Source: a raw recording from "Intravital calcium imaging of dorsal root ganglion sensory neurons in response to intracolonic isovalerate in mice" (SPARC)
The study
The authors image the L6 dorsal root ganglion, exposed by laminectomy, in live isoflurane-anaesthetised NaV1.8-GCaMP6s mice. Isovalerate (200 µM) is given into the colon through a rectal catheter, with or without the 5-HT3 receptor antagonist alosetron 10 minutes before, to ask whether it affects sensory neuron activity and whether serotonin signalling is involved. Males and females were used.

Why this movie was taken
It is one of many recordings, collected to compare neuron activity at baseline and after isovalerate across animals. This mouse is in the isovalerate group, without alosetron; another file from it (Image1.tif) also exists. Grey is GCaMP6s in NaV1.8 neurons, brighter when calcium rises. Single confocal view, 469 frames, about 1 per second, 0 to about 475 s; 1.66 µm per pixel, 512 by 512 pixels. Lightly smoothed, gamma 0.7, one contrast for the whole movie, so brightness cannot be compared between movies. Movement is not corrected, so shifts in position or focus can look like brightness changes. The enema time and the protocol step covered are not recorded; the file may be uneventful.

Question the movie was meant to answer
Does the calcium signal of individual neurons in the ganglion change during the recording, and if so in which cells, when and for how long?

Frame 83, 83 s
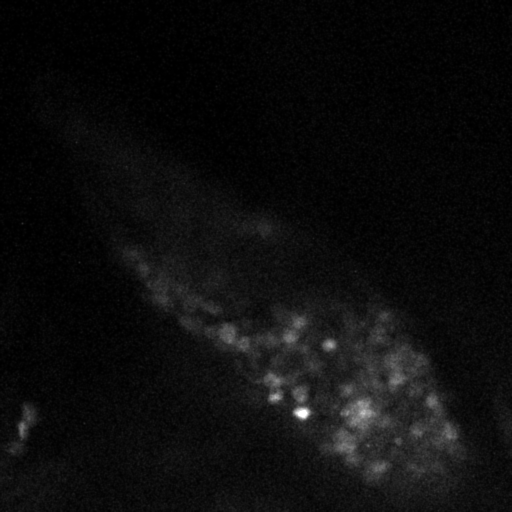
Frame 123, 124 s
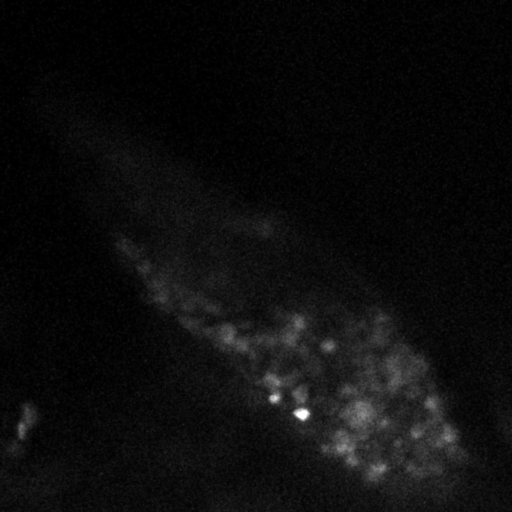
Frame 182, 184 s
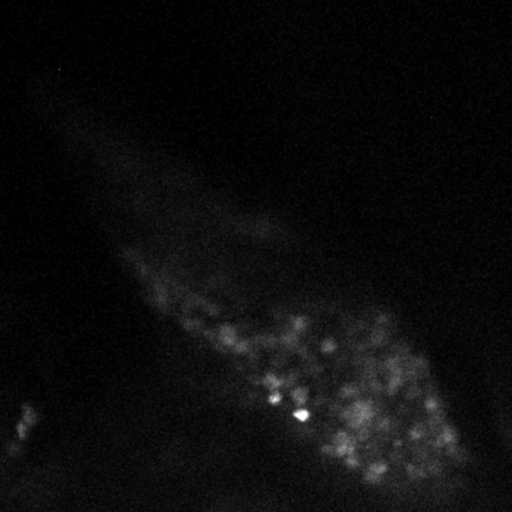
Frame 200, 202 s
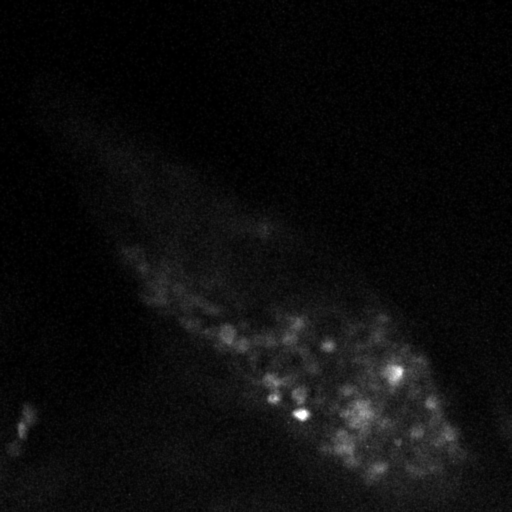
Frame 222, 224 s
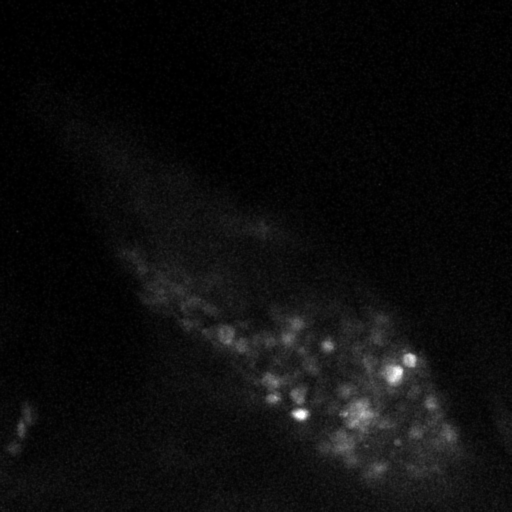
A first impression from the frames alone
Near-identical event times in two files from one mouse may mean a timed stimulus or related data. The summary reports that the same six neurons appear to fire at similar frame numbers in the other recording; that file is not shown here. A free-running rhythm would not be expected to start at the same phase in two separately started recordings, so a step locked to the recording start is the more attractive biological reading. A plainer explanation must be excluded first: the two files could be the same acquisition exported twice, or two planes or channels of one acquisition. In that case the match says nothing about repeatability. If they are separate, the same small set of neurons answered twice, which would be a strong sign of real peripheral input.

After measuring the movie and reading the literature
Same nerve cells fire at matching times twice
In two separate recordings of one mouse's sensory ganglion, the same five or so nerve cells lit up at similar times after each recording began, roughly half of the time within three seconds, and the cause of that timing is not known.

The L6 ganglion holds most colorectal afferents (PMC6513768), so a few of its cells firing together in a live mouse invite the question of whether the gut drove them. The reader noticed that the cells appeared to fire at the same frame numbers in two files, and warned that these might be one recording.

What cannot be tested comes first. There is no stimulus log, no timestamp and no gut recording, so the cause stays open. None of the four other mice opened shares these times.

The match itself is real but looser than 'near-identical'. Five cells could be paired. Eleven cell-episodes have an onset in both files; six agree within three frames, and four differ by 8 to 13. Cell c starts at 189 and 311 in both files, a at 198/199 and 318/316, b at 207, d at 208. Jointly the traces agree only close to zero lag. Two of the five, d and e, are probable matches only: they sit about 10 px apart, largely explained by local tissue displacement, and a blind position test was weak. A sixth cell, f, may be light from its neighbour. At least two cells active in Image1 have no counterpart with the same times in the main file.

The files are almost certainly separate recordings. Pixel noise is not shared; fast motion, which halves of one movie share, is not shared; main steps near frame 124 and drifts in focus, the other does not; and near frame 70 cells a and e answer only in Image1.

Two readings remain. An operator working to a clock, for instance at the rectal catheter, would explain three episodes about two minutes apart with the same largest episode. L6 afferents do answer timed distension or flow ex vivo. A two-minute colonic rhythm that fell in phase by chance is the main rival; mouse 9-6e has groups about 120 frames apart at another phase. Movement gives no clear help: the largest step in main coincides with no episode, Image1 has only weak steps, and a step common to all movies was not significant (p 0.47).

So one mouse shows a repeatable small set of active cells across two files. Nothing shows that isovalerate, or the colon, caused it. The likely source paper could not be opened; a review reports only proportions of responding neurons in the passages read. Repeat activity of colorectal afferents to repeated input would be expected. The protocol file and .czi timestamps would decide.

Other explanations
1. Endogenous ~2 min rhythm (colonic motor complexes, sphincter or bladder cycles) in the same phase by chance: about 25%. For: ~120-frame spacing in both files and in mouse 9-6e at another phase. Against: a phase match within +/-3 frames is about 7/120 (6%) by chance (inference), and shifting by about one cycle does not restore the match (r at most 0.24 beyond +/-20 frames), so the episodes are not interchangeable. Not excluded; no gut recording exists.

2. One acquisition exported twice, or two planes or channels of one: about 4%. Against: unequal length, unshared drift and motion, different first-episode responses. Unshared noise alone would not exclude two planes.

3. Coincidence of unrelated spontaneous firing, helped by my choice of active pairs: about 8%. For: only ~3 episodes, 4 of 11 onsets off by 8-13 frames, unmatched cells. Against: joint r 0.60 vs at most 0.24 away from zero lag.

4. Movement or focus artefact: about 3%. Focus drift does give slow humps in many main cells, but the counted events rise within a few frames in single cells.

5. Within the timed reading, handling of skin or tail, breathing or anaesthesia changes rather than a colonic stimulus cannot be separated from it.

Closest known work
Nearest opened: PMC6513768 (passages). 791 colorectal afferents imaged by GCaMP6f, 90.8% in L6, answering computer-timed distension or luminal flow. Same: sparse L6 neurons in episodes of activity. Differs: ex vivo, stimulus known, 27 s runs. Left as new here: only that, in one live mouse, five cells are active at similar times in two separate files, with no known stimulus.

PMC7991386 (passages): programmed distension and shear, DRG imaging at two planes; distension usually moves the DRG over 30 µm. Motion here is about 2-5 µm.

PMC13257258 (passages): second-hand account of the likely source paper.

PMC7418536 (passages): cyclical colonic motor complexes with rectal nerve bursts, ex vivo; lead for the rhythm rival, viscerofugal and not DRG firing.

PMC3791392 (passages): stretch evokes calcium transients in rectal spinal afferent endings, none in slack colon.

PMC6824308 (passages): intracolonic agonists and distension; no DRG imaging in the passages read.

PMC12401814 (passages): colorectal afferent pathways to brainstem; not informative on timing.

PMC5106201 (not opened): in vivo DRG GCaMP with defined stimuli.

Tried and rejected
Shared noise: none. A few single-frame pairs in the ganglion reached r 0.16-0.19 but none in dark tissue; not examined further.

Shared fast motion: none, with a positive control.

Blind position coincidence: weak, 2 of 8 within 6 px, p 0.03.

Full recruitment order: not fixed. After c and a, e and d swap places between files, so only 'c before a' is kept.

Same clock in other mice: index correlation with 9-6e at lag 0 was -0.05 and -0.07; best shift 34-35 frames (r 0.63, 0.71) was chosen after the fact. Automatic counts in 7-1-192, 5-7-128 and 9-7e show no matching times.

Common movement step near frame 70: p 0.47 over six movies; p 0.02 only after dropping the movie that did not fit, so rejected.

Automatic onset counts for main were contaminated by focus drift and not used.

Could processing have made it? These are single planes without z-projection or frame averaging, every frame kept. Light smoothing, 4-px regions and out-of-focus light can mix neighbours (a, b, f are close), and display clipping flattens peaks; neither creates equal times in two files. If the files were trimmed before deposit, 'time after start' would not be time after acquisition start; this could not be checked.

